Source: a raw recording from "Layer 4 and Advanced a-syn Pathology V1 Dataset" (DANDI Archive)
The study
Alpha-synuclein preformed fibrils, which seed Lewy-like aggregates, were injected into mouse primary visual cortex (V1). Neuronal calcium was then imaged in vivo to follow layer 4 activity 3-6 months after injection and, in another mouse line, activity at an advanced stage of pathology.

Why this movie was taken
It is one of many runs, spontaneous or with visual stimulation, and was not chosen for its content. Live Scnn1a-Cre:GCaMP8s mouse 1161, V1, 6 months after injection; whether it got fibrils or was a control is not stated. The run is labelled DG, read as drifting gratings; stimulus times are not stored. Two-photon GCaMP8s, mainly in layer 4 excitatory neurons, brightens when they fire and does not label aggregates. Left: fluorescence, fixed contrast. Right: same field, dF/F above each pixel's 30th percentile, 0% (black) to +98% (white); speckle is noise, embossed edges are motion. Raw rate 10 Hz, 4 raw frames averaged per frame (0.4 s); 150 frames, 0-59.6 s of clip time, cut from raw frames 223-822 of 1500. Rigidly aligned and smoothed; bleaching not corrected. Scale not recorded; the picture may be rotated or mirrored.

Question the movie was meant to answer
Which labelled cells change in brightness during a visual stimulation run, when, and are the changes shared between cells?

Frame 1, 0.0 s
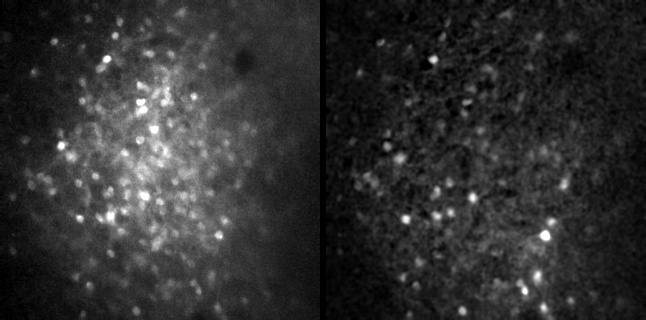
These are layer 4 excitatory neurons in the visual cortex of a live mouse, the main cortical recipients of visual input relayed by the thalamus. When such a cell fires, calcium enters through voltage-gated channels and binds GCaMP8s, which brightens within tens of milliseconds and fades over some hundreds, so each 0.4 s frame sums recent spiking. In healthy V1, drifting gratings drive neurons according to their preferred orientation and direction, and local recurrent excitation, inhibition and arousal scale the response. Seeded alpha-synuclein could disturb that balance, but this animal's treatment is unknown and aggregates are unlabelled.

The clip opens mid-run with the population sparsely active. Many somata are visible in the fluorescence image, packed in a central cluster within hazy signal that is probably neuropil plus out-of-focus cells, yet only a couple of dozen stand clearly above their own baseline. One neuron reaches the top of the dF/F range beside a more weakly raised neighbour, and other active cells are scattered among quiet ones. Several somata in the bright core show little dF/F, so their brightness probably reflects indicator level or resting calcium rather than current firing. Whether a grating is driving these cells cannot be told from one frame.

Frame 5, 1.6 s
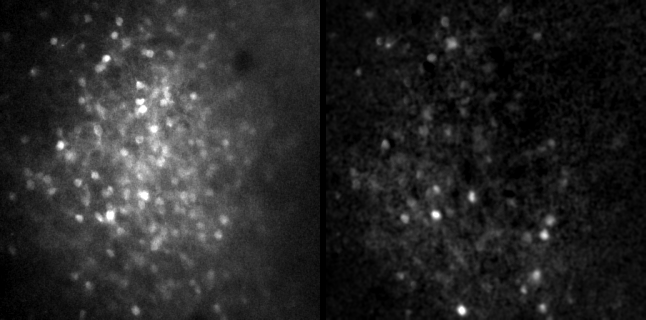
The active set turns over cell by cell instead of the layer 4 population switching together. The most active neuron fades gradually over 1.6 s. Because that outlasts GCaMP8s's own decay, its firing probably tapered off rather than stopping at once. Meanwhile, in the lower-left group, one soma peaks at 0.4 s and then declines, while a nearby one stays moderate until it rises sharply at 1.6 s. Another neuron dims by 1.2 s and rebounds, which suggests renewed spiking. Such opposite timing among close neighbours fits the mixed tuning of mouse V1, where adjacent cells often prefer different stimuli, but independent spontaneous firing would look similar.

The diffuse signal between somata also falls by the end, most clearly on the sparsely labelled side. This could be reduced shared neuropil activity, but a slight focus shift is a real alternative, since fine processes and some cell outlines change at the same time; faint somatic changes are therefore uncertain.

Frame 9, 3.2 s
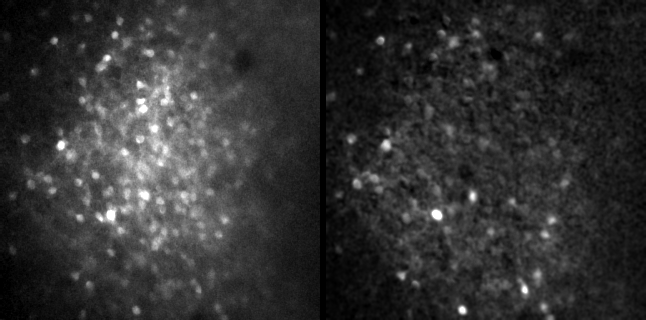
A few layer 4 neurons keep firing while others take over around them. The strongest cell stays at the top of the dF/F range for the full 1.6 s, and its lead over the surrounding tissue hardly changes. GCaMP8s would have faded after a single burst, so this neuron is probably spiking repeatedly. A neighbour that was active at 1.6 s drops to less than half by 2.4 s and then partly recovers, while a neuron near the lower border triples its signal from 2.0 s and reaches the top of the range by 3.2 s, probably a fresh burst. Two adjacent cells on the far side swap rank by 2.8 s, then both weaken, so even close neighbours are only partly in step.

Late in the interval, several somata at the edge of the labelled cluster brighten, one by 2.8 s and others nearby by 3.2 s. This could be shared drive to a local group, but some edge artefacts appear near 2.4 s, and motion could contribute. The diffuse signal also recovers around then, including where few cells are labelled. Movement-linked arousal could raise neuropil activity, though the motion itself could produce the same change.

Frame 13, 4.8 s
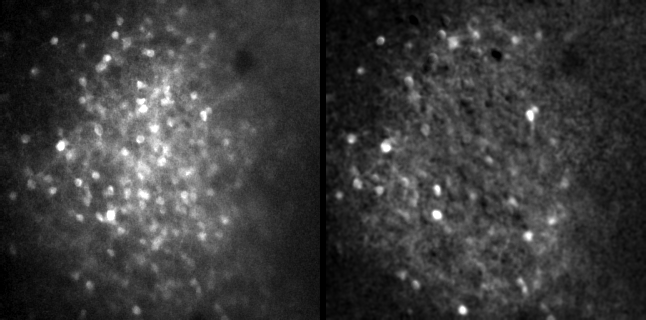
Several layer 4 neurons begin or resume firing within 0.8 s, peaking together at 4.8 s, after a stretch in which activity mostly changed one cell at a time. One neuron at the far flank of the cluster goes from baseline through a moderate signal at 4.4 s to the top of the range, with a dimmer body beside it and a thin process below. The process could be a dendrite carrying calcium. A cell lower in the cluster climbs over the same two frames. On the opposite flank, a cell that had sagged since 3.2 s rebounds from about 40% to near 100% in one frame, and the edge group near it, which had faded by 4.4 s, rises again with it to at least its 3.2 s level. The near-joint onsets on both flanks favour a shared input, although they could still coincide by chance.

Diffuse signal rises too, by about 7% in the labelled core. The cells hold their places and outlines, so a common input or arousal change explains this better than motion.

Slower changes run underneath. The persistent strongest neuron remains active, its close neighbour climbs from 4.0 s, and a third nearby cell fades steadily, so local timing still differs.

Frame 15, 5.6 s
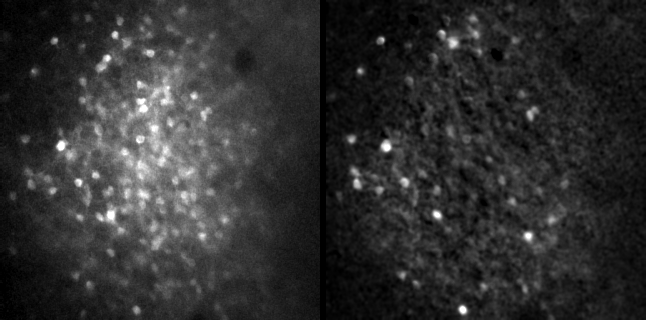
The joint rise at 4.8 s ends for only some of its layer 4 neurons, while others keep firing. The far-flank neuron is still strong at 5.2 s but only moderate by 5.6 s, close to its paired neighbour, as expected if a short burst ended and calcium was being cleared. Its thin process dims sooner, almost gone by 5.2 s. A dendrite's high surface-to-volume ratio would clear calcium faster, though a small focus shift could also hide it. In contrast, the opposite-flank cell and the one lower in the cluster that rose with it stay near the top of the range through 5.6 s, longer than one transient should last, so they are probably spiking repeatedly. Several cells of the edge group also stay raised, and one strengthens.

Near the persistently active cell low in the cluster, a neighbour fades steadily to a moderate signal. Another, farther toward the densely active flank, rises by 5.2 s and stays up, so the decline is not shared by all cells.

Diffuse signal falls by about 9% in the core and by less on the sparsely labelled side. This fits the end of a brief common input or arousal change. The faint ring-shaped somata emerging centrally are weak evidence of new firing.

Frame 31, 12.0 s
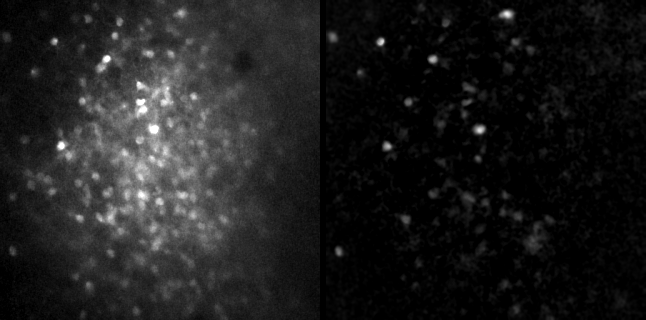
The active set of layer 4 neurons is largely replaced over these 6.4 s, and the shared background activity then drops abruptly. The brain shifts briefly at 6.0 s, drawing somata out diagonally, so cells first seen as it settles by 6.8 s may have begun earlier. The cell low in the cluster and the one near the lower border that were strong at 5.6 s fade to about half by 6.8 s and keep falling. A central neuron appears at 6.8 s, peaks at 7.2 to 7.6 s, sags, recovers by 10.8 s and is faint at 12.0 s, probably from separate bouts of firing. A lower neuron fires a short burst at 8.0 to 8.4 s. Others then start in turn: an upper-flank cell by 9.2 to 9.6 s, an upper-edge cell by 10.0 s, and the central neuron's close neighbour, which climbs slowly and jumps with another flank cell at 10.8 s. This staggered recruitment could reflect successive gratings or spontaneous activity.

Between 11.6 and 12.0 s, diffuse signal falls by about 14% in the bright core and 12% in dim tissue, while several somata stay clearly raised. Bleaching is too slow to explain this, stray light would remove an equal amount everywhere, and the cells' outlines do not change. Reduced neuropil activity is plausible, though a change common to the whole image is not excluded. Less neuropil contamination would also dim somata, so their declines need not all mean less spiking.

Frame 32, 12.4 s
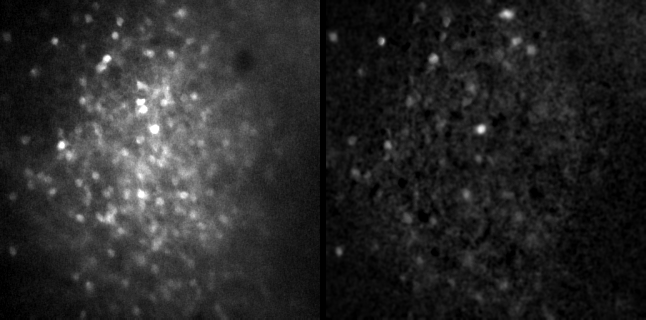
The diffuse signal rebounds by about 10% across the field within 0.4 s, including the sparsely labelled side, so the low background at 12.0 s was brief rather than the start of a quiet state. Returning shared neuropil activity could do this, but layer 4 somata do not all follow. An isolated upper-flank neuron and one on the middle flank lose about a third of their signal while the background around them rises, so their firing probably tapered. Other somata simply fail to rise with the haze and look darker against it; few fall below their own baseline. The cells keep their places and outlines, so a focus shift is an unlikely cause of the rebound.

The strongest central neuron stays near the top of the range through both the fall and the rise, so its signal is mostly its own and it is probably still spiking. Two adjacent cells near the upper edge, faint at 12.0 s, brighten together by more than the background gains. They may have begun firing on shared input, although one frame cannot establish this.

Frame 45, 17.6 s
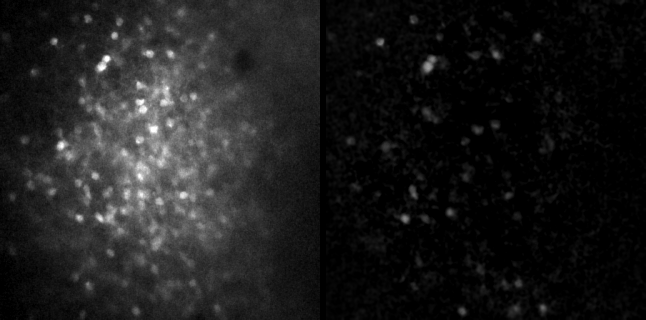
A new set of layer 4 neurons takes over, then the shared background signal collapses. In a touching pair on the upper flank, one cell is already moderately raised at 12.4 s and climbs to about 90% by 14.0 s. Its partner jumps from weak at 13.2 s to the top of the range at 13.6 s, with a faint process, probably a dendrite, below, so for about a second the two fire strongly together. The first then declines while the partner stays strong through 16.8 s, too long for one GCaMP8s transient, so it is probably spiking repeatedly. A lower-flank neuron rises by 12.8 s, is strongest around 15.2 s and weakens by 16.0 s.

The long-active central neuron sags from 12.4 to 14.0 s and recovers by 14.8 s, and two close neighbours become active with it by 15.2 s. All three fade by 16.8 s, suggesting brief shared input, though the neighbours differ in strength and timing.

Between 16.8 and 17.6 s, diffuse signal falls everywhere by about 12%, including the sparsely labelled side, while many somata stay weakly raised and recognisable. As at 12.0 s, reduced neuropil activity is plausible, but a change common to the whole image could contribute, so the accompanying somatic dimming need not mean less spiking.

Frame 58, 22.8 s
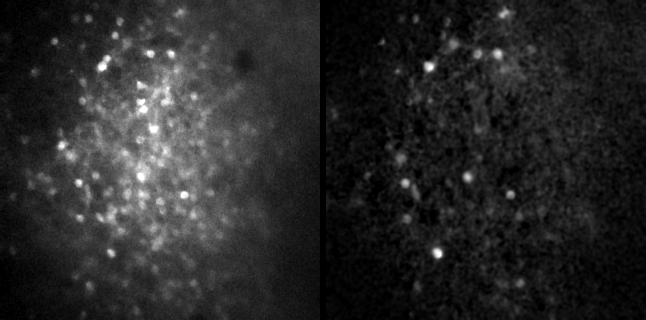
A short-lived set of layer 4 neurons hands over to a smaller, stronger one, partly in step. Both cells of the touching pair on the upper flank fade by 20.0 s. Between then and 21.2 s, one of them returns to the top of the range, while a lower-flank neuron and one near the upper edge jump from weak or baseline signals. This near-joint onset suggests shared input, possibly a new grating, but the cells then diverge: the upper-edge cell is weak by 22.0 s and the flank cell moderate by 22.8 s, while the pair member remains strong. Another neuron, lower down, is already strong at 20.0 s and stays so through 22.8 s, so it is probably spiking repeatedly. A central neuron builds more gradually from 21.2 s.

Diffuse signal rises and falls repeatedly while these strong somata persist, and it is not always uniform. At 19.6 s it climbs by about 10% along the active lower flank while the opposite side is unchanged; between 21.2 and 22.8 s it climbs by 6 to 12% on that opposite side while the flank stays flat or falls. Regional shifts of this kind suggest local neuropil activity, perhaps from input to different parts of the visual map. They are poorly explained by stray light or slow arousal, although focus may contribute.

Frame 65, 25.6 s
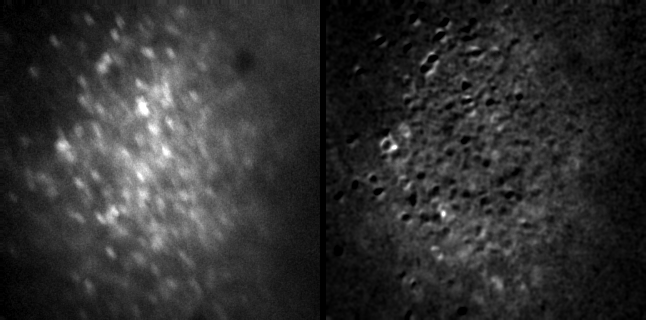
The active set of layer 4 neurons shrinks almost cell by cell, then the tissue itself moves. The pair member on the upper flank drops sharply by 23.2 s and the upper-edge group is gone by 24.8 s. The persistent lower neuron and the central one decline gradually from 22.8 s, consistent with dwindling spiking rather than one abrupt stop. Against this trend, a lower-flank neuron jumps to the top of the range at 24.0 s and falls by 24.8 s, like a short burst. Two touching somata farther in brighten at 24.8 s; one then becomes strong at 25.2 s while its partner stays weak, so shared input, if any, drives them unequally.

At 25.6 s nearly every soma is stretched along one diagonal, with paired dark and bright edges. The brain probably shifted as the animal moved, faster than rigid alignment could correct. Somatic losses here are therefore not evidence of silencing. The raised diffuse signal could include movement-linked arousal, but smearing and refocusing prevent a firm reading.

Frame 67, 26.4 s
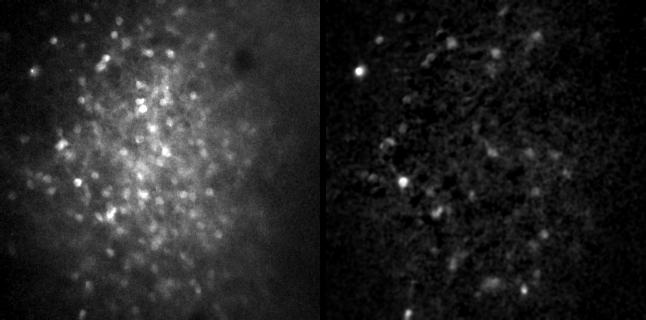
The tissue settles back into place and layer 4 reappears largely intact, with sparse firing in a few cells. At 26.0 s most somata are still drawn out; by 26.4 s they are compact and back in their familiar arrangement, which supports brain movement, not silencing, as the cause of the losses at 25.6 s.

An isolated neuron beyond the upper flank goes from baseline to the top of the dF/F range at 26.0 s and stays there. It brightens while other cells remain smeared and holds as they sharpen, so it probably began a real burst. A lower-flank neuron and one at the lower border stand out at 26.4 s, but motion could have hidden an earlier onset. Several lower somata raised at 26.0 s weaken.

Diffuse signal drops by 26.4 s, even where few cells are labelled. Smearing of somata alone explains that poorly; a focus change or fading movement-linked neuropil activity fits better, but these cannot be separated.

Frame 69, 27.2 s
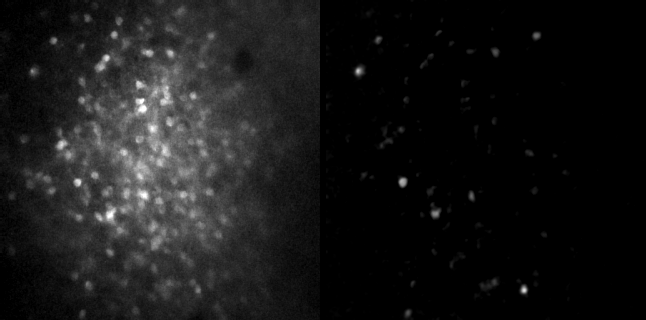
Most layer 4 neurons stay quiet while a few keep firing, and the shared background falls away in two steps. Against the first fall, a neuron near the lower edge rises from moderate to the top of the range by 26.8 s, and a smaller cell inside the lower cluster also strengthens. Their rise against a shrinking background supports real spiking. The neuron at the lower border fades by 26.8 s, so its signal was probably the tail of a short burst.

The isolated upper-flank neuron and the lower-flank one are still strong at 26.8 s, then weaken at 27.2 s together with the lower-edge neuron, each losing 20 to 30 points of dF/F, although all three remain the brightest cells. Reduced firing with calcium clearance is plausible, but the diffuse signal falls by a further 7% in that same frame, so some of this dimming is probably shared. Somata stay compact and in place, making lateral motion unlikely. The loss is proportional in bright and dim tissue, as reduced neuropil activity or a field-wide change would give and added stray light would not; a small focus shift remains possible.

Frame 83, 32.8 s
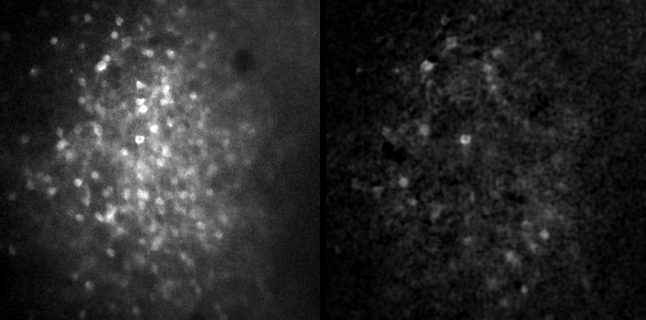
Layer 4 firing passes to new cells, one of them a central neuron that starts at the end. The lower-edge neuron peaks at 28.0 to 28.4 s and dwindles by 32.0 s. Two or three neighbours farther up that side emerge from 29.2 to 30.4 s; one stays strong at 30.8 s even as diffuse signal falls, so they probably fire on their own account, perhaps on shared input. The lower-flank neuron falls to baseline by 30.4 s and jumps back to a strong signal at 31.6 to 32.0 s, a second bout rather than slow calcium clearance. The isolated upper-flank neuron also recovers to a moderate level by 31.2 s, then fades, so the two no longer move together.

At 32.8 s a central neuron brightens from weak to moderate as a ring, its indicator in cytoplasm and largely excluded from the nucleus. An upper-flank and an upper-edge cell rise in the same frame. Diffuse signal climbs too, but few somata fall below their own baseline and the cells keep their outlines, so this is more likely new firing, perhaps on shared input, than a change of focus.

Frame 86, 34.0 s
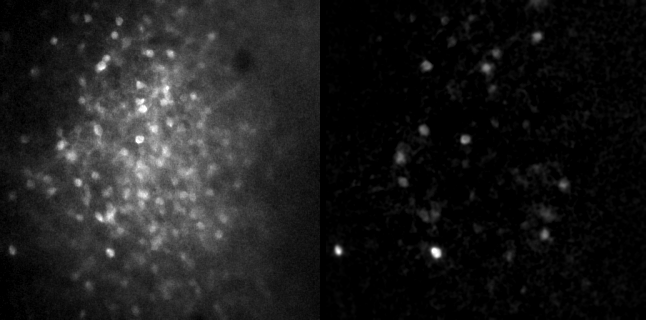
Two widely separated layer 4 neurons switch on together and outshine the rest of the active set. One sits at the lower border of the cluster and the other is isolated beyond its lower flank. Both are near baseline at 33.2 s. The border cell reaches the top of the dF/F range at 33.6 s, while the isolated one is about halfway there and arrives only at 34.0 s, even though the background is then collapsing, so both are probably spiking strongly. Their matched onset could reflect shared tuning to a new grating or a common spontaneous input, but a single coincidence cannot show which.

Other cells keep different timing. An upper-flank cell and a lower one on the same side peak near 33.2 s, then weaken, while a soma between them emerges only at 33.6 s.

The central ring-shaped neuron stays active throughout, with a thin process, probably a dendrite, faintly raised below it at 33.6 s, which fits continued firing. Diffuse signal falls everywhere by 34.0 s, so modest somatic dimming need not mean less spiking.

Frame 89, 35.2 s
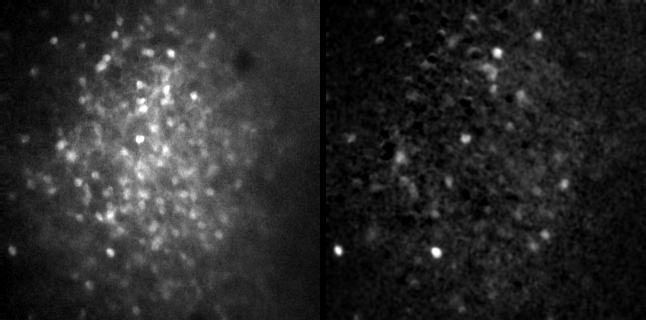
The two widely separated layer 4 neurons that began together at 33.6 s keep signalling, and a third joins them. The isolated cell beyond the lower flank stays near the top of the dF/F range from 34.0 to 35.2 s. Its lower-border counterpart sags by 34.8 s and recovers at 35.2 s, so both probably fire repeatedly but are not perfectly matched. An upper-edge neuron, weak through 34.4 s, jumps at 34.8 s and strengthens by 35.2 s, outstripping the background and so probably starting a burst. Two upper-flank cells that were active at 33.2 s lose about half their signal per frame from 34.0 s and are near baseline by 34.8 s, as expected when firing stops and calcium is cleared.

Diffuse signal bottoms out at 34.4 s and then climbs everywhere, including the sparsely labelled side, which shared neuropil activity could explain. At 34.8 s, however, somata are slightly drawn out and about a fifth of soma area dips below baseline, and most of this reverses by 35.2 s, so the tissue probably shifted briefly. The central neuron's blurred dip and sharp recovery fit this, and faint new somata nearby are weak evidence of firing.

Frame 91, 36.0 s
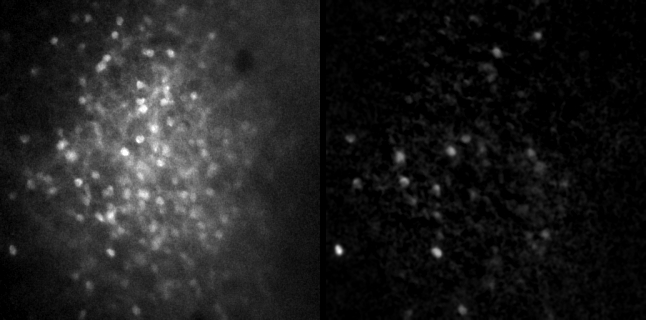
Layer 4 firing passes from one central cell to its near neighbour while the shared background drains away. The established central neuron is still moderate at 35.6 s and weak by 36.0 s. A soma just beside it rises from a faint signal at 35.2 s to moderate at 35.6 s and strengthens at 36.0 s, against the falling background, so it is probably spiking. A cell on the lower flank climbs in the same way, but two similar onsets do not establish a common input.

The upper-edge neuron that began at 34.8 s declines in both frames, like a short burst followed by calcium clearance. The two widely separated cells now diverge: the isolated one stays strong, while its lower-border counterpart drops at 36.0 s. This weakens the case for sustained shared drive.

Diffuse signal falls in two steps, by about a tenth in total, even where few cells are labelled. The fall is proportional in bright and dim tissue, so reduced neuropil activity, or a change affecting the whole image, fits better than less stray light. Modest dimming elsewhere need not mean less spiking.

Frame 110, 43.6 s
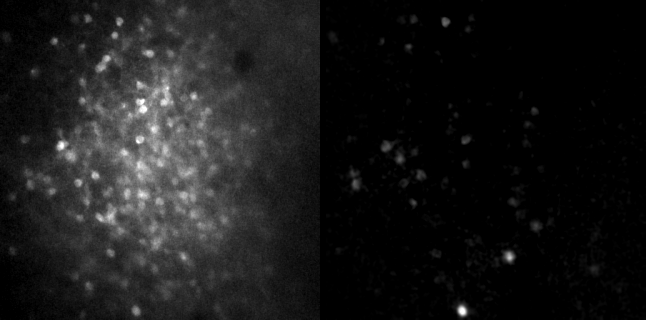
Layer 4 firing thins to a long lull before a different pair of neurons becomes strongly active. The lower-border cell of the earlier pair fades by 37.2 s and is nearly gone at 38.4 s. Its isolated counterpart drops at 37.2 s but rebounds by 39.6 to 40.0 s, then disappears by 42.0 s. They therefore diverge further, and the rebound probably reflects renewed spiking. A flank group is active at 37.2 s but silent by 38.4 s, and from 38.0 to 42.4 s at most three somata stand clearly above their surround. Two upper-edge neighbours brighten briefly at 41.2 s, then the diffuse signal falls to its lowest of this interval at 41.6 to 42.0 s with the cells still sharp, so this trough is not a smear.

At 42.4 s somata are drawn out diagonally, so brain motion probably hides some activity there. The bottom-edge neuron is already rising during the smear and reaches the top of the range by 43.6 s. Another cell above it jumps from baseline only at 43.2 s, as diffuse signal climbs by about a tenth on its side of the field but hardly on the opposite flank. Both outshine a low background, favouring real firing. The regional rise suggests local neuropil input, perhaps the drive to that cell, but motion blurs the onset order.

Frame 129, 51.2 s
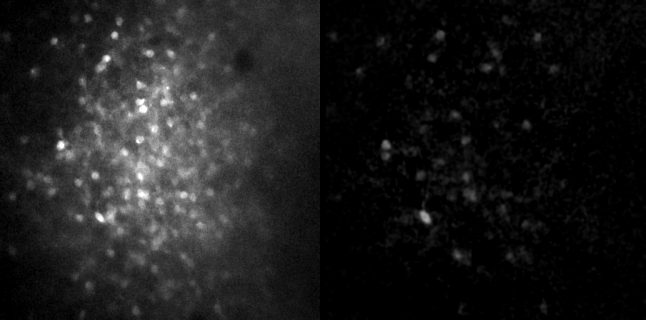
Layer 4 activity falls into a second lull, then returns through one neuron, a central group and finally a flank cell. The bottom-edge neuron stays strong at 44.8 s, but both it and the cell above it are faint by 46.0 s, when no soma stands clearly above its surround. Somata remain sharp then, so lateral smearing does not explain the quiet, although a low background exaggerates it. The upper cell alone returns from 46.4 s, probably a fresh bout of spiking, peaks at 47.6 to 48.0 s and is weak by 50.0 s.

One central neuron joins at 47.2 s, is strongest at 48.0 to 48.4 s and is already waning by 48.8 s. Several others rise together at 49.6 s, and most weaken by 51.2 s. In that frame diffuse signal holds or rises slightly within the labelled core while it falls in most of the surrounding tissue; at 50.0 s it falls almost everywhere, but least in the core. That regional difference favours local neuropil activity, perhaps from shared input to the central group.

By 51.2 s a lower-flank neuron has brightened strongly, with a thin process, probably a dendrite, and a pair on the middle flank rises more modestly.

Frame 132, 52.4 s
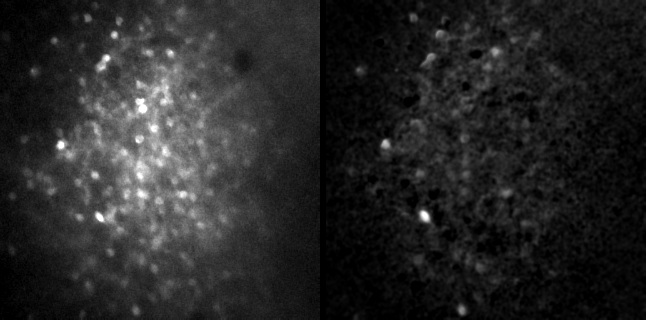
Three layer 4 neurons strengthen while the tissue probably shifts out of its usual focal plane. The lower-flank neuron reaches the top of the dF/F range by 51.6 s and stays there, so it is probably spiking repeatedly. Its dendrite-like process shortens to a stub at 52.0 s and cannot be told from the rising background at 52.4 s although the soma remains bright. Faster calcium clearance in a thin dendrite or a focus shift could each do this. In the middle-flank pair, one cell strengthens at 52.0 s while its partner fades, so any shared input drives them unequally. The bottom-edge neuron also rises clearly at 52.0 s and holds, probably a new bout after its silence at 46.0 s.

Diffuse signal climbs from 52.0 s, even on the sparsely labelled side, while several somata sink below baseline at 52.4 s and upper cells become crescents. An oblique process sharpens at the cluster's edge, further favouring motion or a focus shift. Movement-linked arousal could add neuropil activity, but the missing somata are not evidence of silencing.

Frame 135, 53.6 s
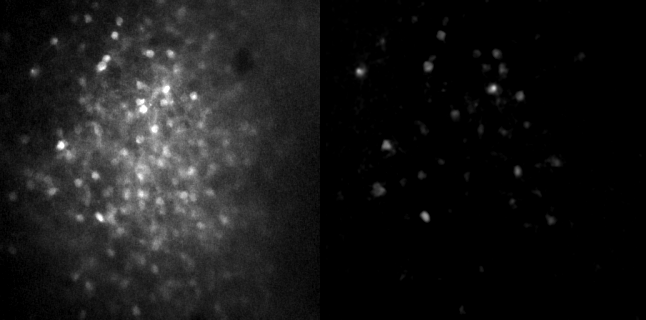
The touching upper-flank pair of layer 4 neurons changes leader as the tissue returns toward its usual focal plane, and several cells begin firing as the shared background drains away. At 52.4 s one pair member was the brighter; by 52.8 s it has faded and its partner, at baseline until 52.0 s, has jumped, reaching a strong, round signal at 53.2 s before falling by nearly half at 53.6 s. A displaced cell would only return to its baseline, so this looks like a short burst in the partner. Elsewhere the dark, soma-sized dips of 52.4 s fade and outlines recover, supporting displacement rather than silencing for those cells.

An upper-core neuron emerges at 52.8 s and strengthens through 53.6 s, with a neighbour rising beside it more weakly. The isolated upper-flank cell jumps only at 53.6 s. All three brighten against a collapsing background, so they are probably spiking. Their staggered onsets could reflect a shared input that recruits cells unequally, but refocusing may have delayed when the first two became visible.

The earlier active cells wane: the bottom-edge neuron is almost gone by 53.6 s, like the end of a short bout, while the lower-flank neuron declines to moderate. Diffuse signal lingers longest over part of the labelled core, which fits local neuropil activity, then falls everywhere, so some of this dimming is probably shared.

